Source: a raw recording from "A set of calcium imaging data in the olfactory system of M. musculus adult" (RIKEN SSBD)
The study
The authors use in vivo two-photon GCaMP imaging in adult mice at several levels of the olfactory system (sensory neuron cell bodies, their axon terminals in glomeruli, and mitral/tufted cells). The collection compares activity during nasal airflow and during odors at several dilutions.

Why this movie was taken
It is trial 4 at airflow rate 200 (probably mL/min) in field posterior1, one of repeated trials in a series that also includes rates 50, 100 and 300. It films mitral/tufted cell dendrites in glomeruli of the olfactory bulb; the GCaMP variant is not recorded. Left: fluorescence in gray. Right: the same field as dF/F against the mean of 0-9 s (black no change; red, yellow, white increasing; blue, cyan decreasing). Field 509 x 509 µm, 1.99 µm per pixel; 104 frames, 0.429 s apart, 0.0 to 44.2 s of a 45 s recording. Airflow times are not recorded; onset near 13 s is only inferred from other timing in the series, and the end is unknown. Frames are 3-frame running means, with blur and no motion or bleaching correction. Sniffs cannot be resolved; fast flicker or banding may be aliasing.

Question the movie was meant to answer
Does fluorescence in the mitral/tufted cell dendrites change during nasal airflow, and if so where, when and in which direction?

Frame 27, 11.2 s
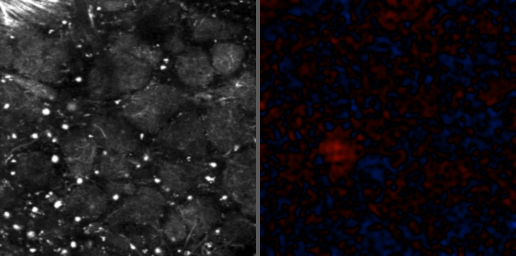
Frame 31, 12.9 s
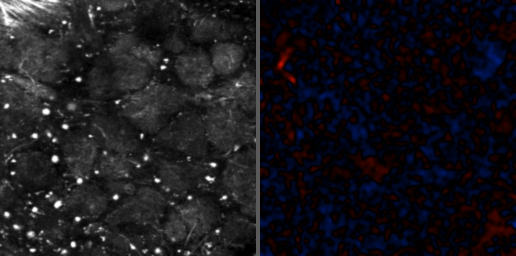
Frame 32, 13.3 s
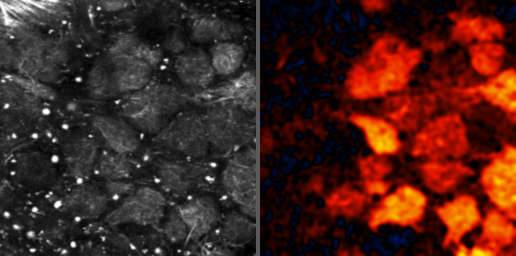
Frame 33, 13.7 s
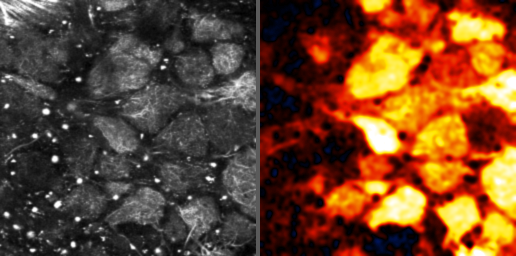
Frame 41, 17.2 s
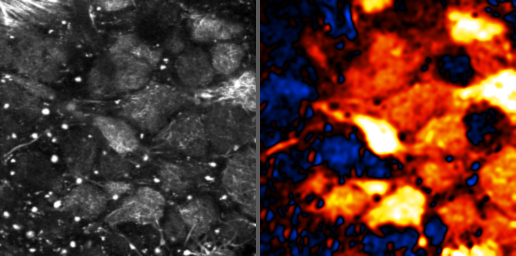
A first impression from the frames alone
A spontaneously active glomerulus is suppressed during the response and then active again. The frames show this tuft active alone near 11.2 s, below baseline through most of 15.0-24.5 s while most neighbours are excited, near baseline at 24.9 s, then active from 28.8 s and pulsing to the last frame. The notes report the suppression in all four trials at this rate and almost none in one trial at rate 50. A channel with tonic activity has something to lose, so reduced tonic sensory input and lateral inhibition both fit. Activity after airflow is stronger and more frequent than before it, which neither idea explains by itself.

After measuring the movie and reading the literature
Airflow dims one glomerulus, which brightens afterwards
While strong nasal airflow excites most of a patch of one mouse's olfactory bulb, one small unit dims, more so at higher airflow, and then stays brighter than before for at least 15 seconds after the response ends, in all four movies measured at the two highest rates.

What causes this behaviour is untested here: sensory input, inhibition, breathing and brain state are not recorded. One test went against simple rebound: an adjacent tuft dips 8.5-13.5% yet stays near baseline afterwards in 4 of 4 movies at rates 200-300.

Nasal airflow excites most mitral/tufted tufts in this field, but one wedge-shaped glomerulus dims. In the main movie it shows small baseline events (+11% at 11.2 s), falls from about 14.6 s to -21% at 18.4 s, recovers near 25.3 s as excited neighbours decay, and reaches +33 to +36% at 29 and 34 s.

The dip is present in 4 of 4 movies at 200-300 (-10 to -22%), weaker at 100 (-8%), and not significant at 50 (-3.5%, p=0.09). It lies outside baseline placebo windows in all six movies. It grows with rate (rho -0.94), with only one movie per rate except 200. The later rise is +15 to +25% in the same 4 movies, +9% at 100 and +4% at 50.

Motion is sub-pixel and similar at all rates. Lower-left tissue changes by under 4% in the dip window and puncta there dim 3-6% without a rate trend, but puncta inside the tuft dim 2-11%, and a nearby bright band of unknown nature also dips and rises. A small optical contribution is thus possible. It does not account for the tuft outline, the grading and the overshoot. Frame averaging, smoothing and compression could change sizes but should not create the sequence; no tuft pixels clip, and the dF/F panel agrees.

The reader's 'stronger and more frequent pulses' is only partly held up: the mean level and fluctuation rise at 200-300, while event counts are 8 before and 9 after over six movies (3 to 7 at 200-300, 5 to 2 at 50-100).

The rise is not unique to this tuft. Four glomeruli quiet in the dip window also rise at 200-300, though only 29 of 130 overlapping quiet positions do so consistently. One excited glomerulus stays raised and another falls below baseline. Dip and rise may be separate events; their sizes are not significantly linked across movies (p=0.16).

The nearest opened paper, PMC11908152, reports graded suppression of mitral/tufted glomeruli beside excited ones for odors. PMC8059884 links such suppression to lower glutamate. What remains new is plain airflow and the slow after-effect, unless the likely source, Iwata et al. 2017, which could not be read, shows them.

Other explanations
The four whole-package accounts below are alternatives and sum to about 1.

1) Reduced sensory input during continuous flow, then stronger input as breathing resumes or receptors recover. For: rate-graded; PMC8059884 finds suppressed M/T calcium nearly always paired with reduced glutamate. Against: no input imaging or breathing trace; an adjacent tuft dips without rising. 0.4.

2) Lateral inhibition, then intrinsic or circuit rebound. For: dip grows as neighbours are recruited; pixel dip-post r negative at 100-300. Against: adjacent tuft dips without rebound (4 of 4); quiet glomeruli rise without a clear dip; across-movie link p=0.16; maximum comes 4 or more seconds after recovery. 0.25.

3) Either cause of the dip plus an independent state or breathing change. For: rise shared with some quiet glomeruli. Against: 101 of 130 quiet positions lack a consistent rise; wedge pulses do not correlate consistently with other glomeruli. 0.28.

4) Blood absorption, focus, drift or bleaching. For: puncta dim 3-6% (2-11% in the tuft); a nearby bright band at about x16-46, y74-104 also dips 9-15% and later rises 8-21% at all rates, identity unknown. Against: tuft outline, rate grading, overshoot, adjacent strip moves the other way. 0.07.

Spill-over from excited neighbours has the wrong sign during the dip; it can only shrink it. In the late period some red spill-over could add a few percent (left strip +4..+8%), less than the tuft's +15..+25%.

Processing: the 3-frame mean, smoothing, 8-bit compression and lack of offset subtraction alter sizes, sharpness and pulse counts, but should not create a several-second, rate-graded dip and rise in one tuft; both panels show it, without clipping. Both panels share the raw data, so this is not an independent replicate.

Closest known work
Nearest: PMC11908152 (passages opened). Two-photon imaging of mitral/tufted glomeruli in awake mice; stronger excitation in the field goes with stronger suppression in a subset (correlated in 18 of 27 preparation-odor pairs); it notes that spontaneously active inputs could be suppressed by interglomerular inhibition. Same: graded suppression beside excited neighbours. Differs: odor concentration, not plain airflow; no later rise in the passages read.

PMC8059884 (opened): M/T calcium suppression nearly always accompanied by reduced glutamate; inhalation occasionally lowers ongoing glutamate, likely through clean air. Differs: no airflow-rate series.

PMC13116878 (opened): basal glomerular activity, partly airflow-driven, that allows graded decreases ('Inhibited-glomeruli'). Differs: nostril plugging, Twitch-2B.

PMC7335155 (opened): inhibitory odor responses seen in sensory-axon glomeruli. Differs: odors, input side.

PMC3027679: nasal flow rate reshapes bulbar odor responses in rats; only the abstract opening seen.

Iwata et al. 2017: not opened.

Left as new, if the source does not show it: the same tuft dimming with plain airflow rate and then staying raised for 15 s or more, in 4 of 4 movies at 200-300.

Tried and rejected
First puncta control subtracted a broad blur and gave losses near the tuft of 5-18%, rising with rate; it is biased by brightening neighbours and was redone with a local ring (3-6% outside, 2-11% inside the tuft). First mask was built from the dip it measured; replaced by an anatomical ellipse and a held-out mask. My earlier wording that the later rise is largely non-selective is withdrawn: 29 of 130 quiet positions meet it. My earlier statement that rate 100 is within noise is narrowed: it exceeds placebo windows, though only 1.3-1.5 single-frame SDs. 'More frequent pulses' is flat overall (8 to 9), up at 200-300 (3 to 7), down at 50-100 (5 to 2). Dip-post link across movies p=0.16. Wedge pulse synchrony with other glomeruli inconsistent in sign. One late baseline event in 200_2 peaks near 12.9 s, just before the response.

